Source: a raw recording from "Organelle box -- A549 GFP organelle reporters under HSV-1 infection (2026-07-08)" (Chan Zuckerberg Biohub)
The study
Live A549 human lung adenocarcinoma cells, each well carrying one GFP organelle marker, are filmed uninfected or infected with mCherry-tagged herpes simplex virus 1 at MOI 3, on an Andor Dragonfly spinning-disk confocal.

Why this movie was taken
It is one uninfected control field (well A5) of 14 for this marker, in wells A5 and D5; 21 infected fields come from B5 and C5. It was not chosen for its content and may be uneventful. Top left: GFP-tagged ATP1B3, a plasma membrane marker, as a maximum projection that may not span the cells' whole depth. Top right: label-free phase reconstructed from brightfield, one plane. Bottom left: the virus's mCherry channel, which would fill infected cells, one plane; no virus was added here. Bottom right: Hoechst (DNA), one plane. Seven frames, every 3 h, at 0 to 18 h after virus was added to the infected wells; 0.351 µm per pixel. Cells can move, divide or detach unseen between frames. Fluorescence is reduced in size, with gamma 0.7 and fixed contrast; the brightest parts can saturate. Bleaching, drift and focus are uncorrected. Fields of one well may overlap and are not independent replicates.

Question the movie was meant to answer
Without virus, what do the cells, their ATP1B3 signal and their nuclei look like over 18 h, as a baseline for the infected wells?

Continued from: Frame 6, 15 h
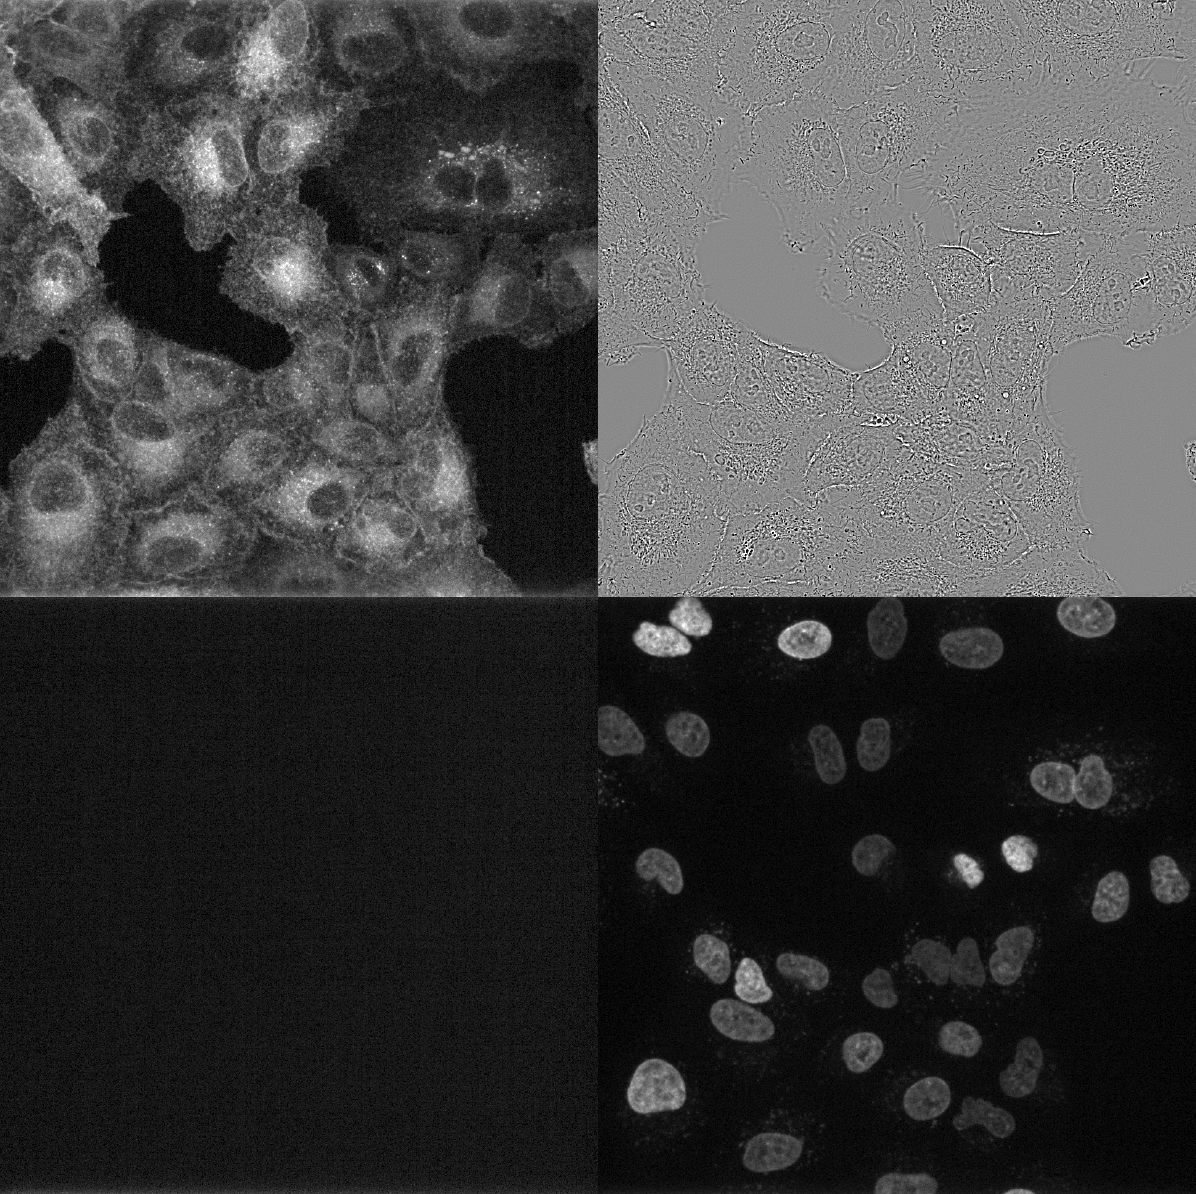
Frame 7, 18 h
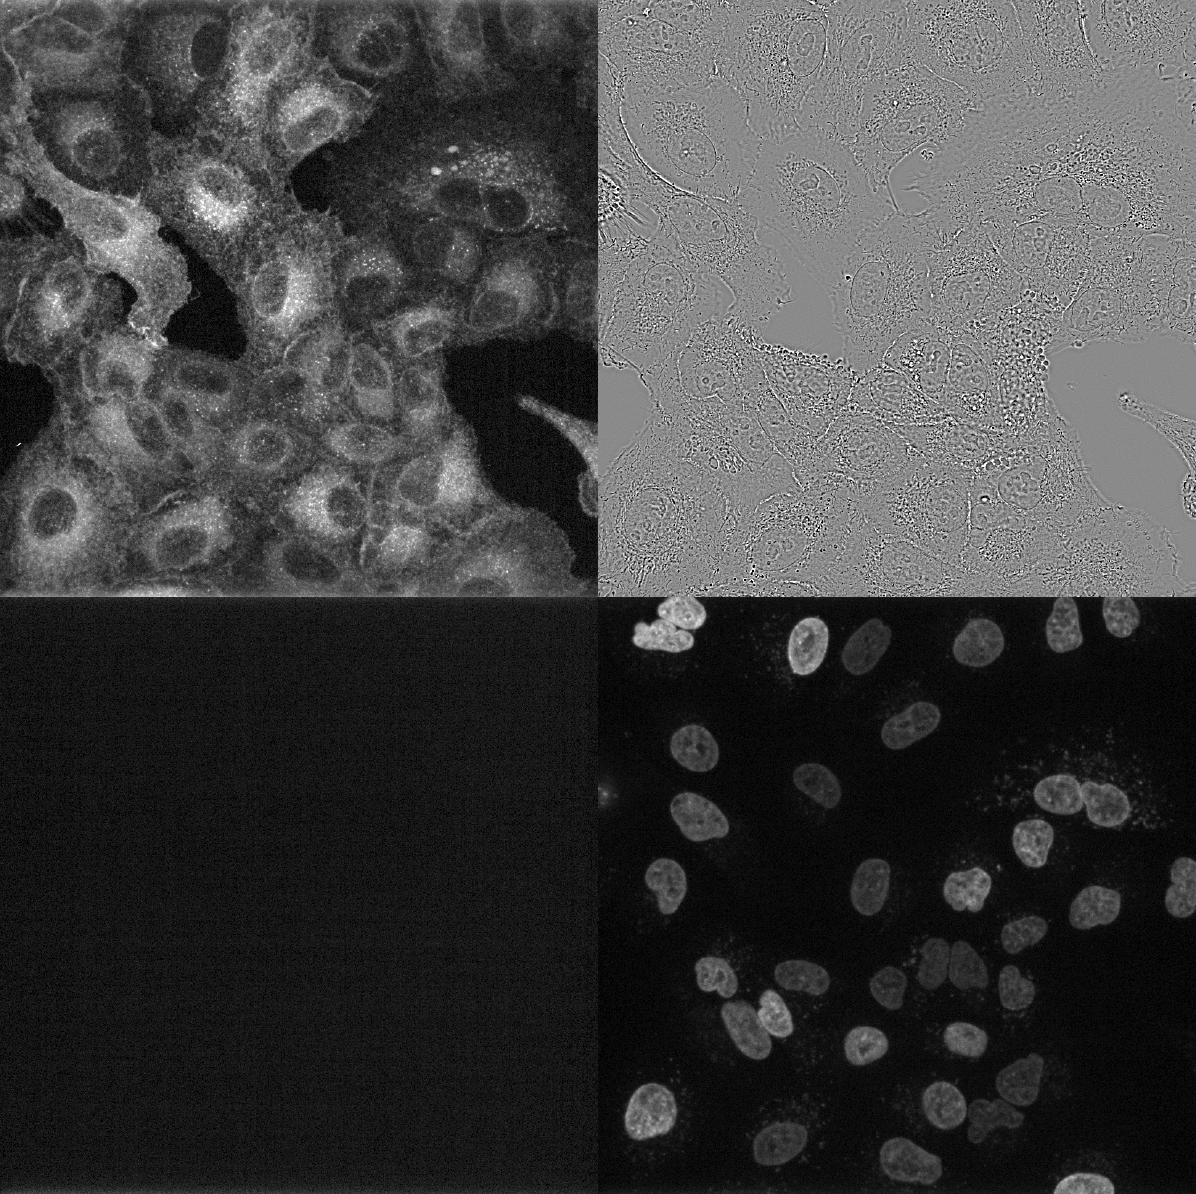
The cells are still dividing and migrating, and they now cover most of the field, about 88% against 61% at 0 h. The bright cell at the upper left has moved about two nuclear lengths, roughly 40 µm, into the central gap, nucleus included. Its broad front now touches the bridge, where ATP1B3 is concentrated at the tip, probably in folded or overlapping membrane. Other cells are spreading at the lower right.

The two upper cells that had parted by 15 h are now farther apart. The small, compact nuclei below the binucleate cell have enlarged and dimmed, supporting early G1 daughters; both cells keep ATP1B3 puncta. Two nuclei replace one near the bridge's right end and at the upper right, with combined Hoechst signals close to the single nuclei's, suggesting further divisions, though migration remains possible.

The binucleate cell still holds many puncta. Two of the largest, 3 to 4 µm across, now sit apart from the cluster and look round, perhaps swollen or fused endolysosomes, but they are no larger than the biggest bodies at 6 to 12 h. The top-left nuclei are pressed together and one stays lobed, yet an ATP1B3 line runs between them, so they lie in two cells. With mCherry empty, movement, division, puncta and irregular nuclei all belong to the uninfected baseline.

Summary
These A549 cells form a growing, motile epithelial layer in which ATP1B3, the Na⁺/K⁺-ATPase β3 subunit, marks cell edges and contacts, with a juxtanuclear pool and puncta that are probably Golgi and endolysosomal. From other work, β subunits help the pump mature and reach the surface, where it maintains ion gradients (PMC8192048).

At 0 h the cells sat in islands of interphase cells. By 6 h one had condensed chromosomes and spiky, ATP1B3-lined fibres, another was in late anaphase or telophase, and a third had granular, probably prophase chromatin. By 9 h the telophase cell and the granular nucleus had each given way to two interphase nuclei. The upper mitotic cell and its elongated neighbour had become four ATP1B3-rich cells, so rounding was reversible and led to division. Further divisions are likely from single nuclei replaced by pairs at 6, 12, 15 and 18 h, several with the parent's Hoechst signal conserved across the pair. Daughters and migrating cells bridged the islands by 9 h, and cell cover rose from about 61% to 88% by 18 h. Nuclei in the field rose from about two dozen to the upper thirties, though some may have migrated in.

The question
The movie answers the question clearly for this field, but only partly as a general baseline. Without virus, cells stay attached, spread, migrate and divide. ATP1B3 keeps its edge, contact and juxtanuclear pattern, with variable expression and changing puncta (0 to 18 h). Most nuclei remain interphase with textured chromatin; condensation and rounding at 6 h resolve by 9 h, while some nuclei are lobed or paired. mCherry stays empty throughout. Two other control fields, one from well D5, also gain cover with no mCherry; in one infected field mCherry fills cells from about 9 h and cover falls by more than half.

One field and 3 h sampling limit the result, and most divisions are inferred from before and after. ATP1B3 intensity cannot be read as protein amount, because thickness, bleaching and focus are uncorrected.

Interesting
1. The apparently binucleate cell persisted for 18 h without visibly dividing. Its largest ATP1B3 puncta grew between 0 and 6 h and then stayed about that size, without becoming fewer. This could reflect endolysosomal swelling or clustering, perhaps with cell-cycle arrest. I am fairly confident of the early enlargement, not the cause. LAMP1 and RAB7 staining, with a FUCCI reporter, would test it.

2. A cell with a bilobed nucleus at the lower right from 0 to 12 h was replaced at 15 h by two cells, and one daughter nucleus was deeply lobed and stayed so at 18 h. At the top left, a bright lobed nucleus likewise became two, with an ATP1B3 line between them by 15 to 18 h. Lobed nuclei may therefore be compatible with division in these cells; chromosome missegregation or faulty envelope reassembly could shape the daughters. My confidence is moderate. Imaging H2B, lamin A and a membrane marker every 5 min would decide.

3. ATP1B3 contact lines were changeable: the one between two upper cells was clear at 12 h and gone by 15 h, when the cells had parted there, while one between two lower cells faded and sharpened again as the cells stayed together. β1 subunits bind each other between neighbouring epithelial cells (PMC6539428); whether β3 does here is a guess. Imaging with E-cadherin in z-stacks, plus ATP1B3 knockdown, would separate adhesion from edge-on membrane geometry.

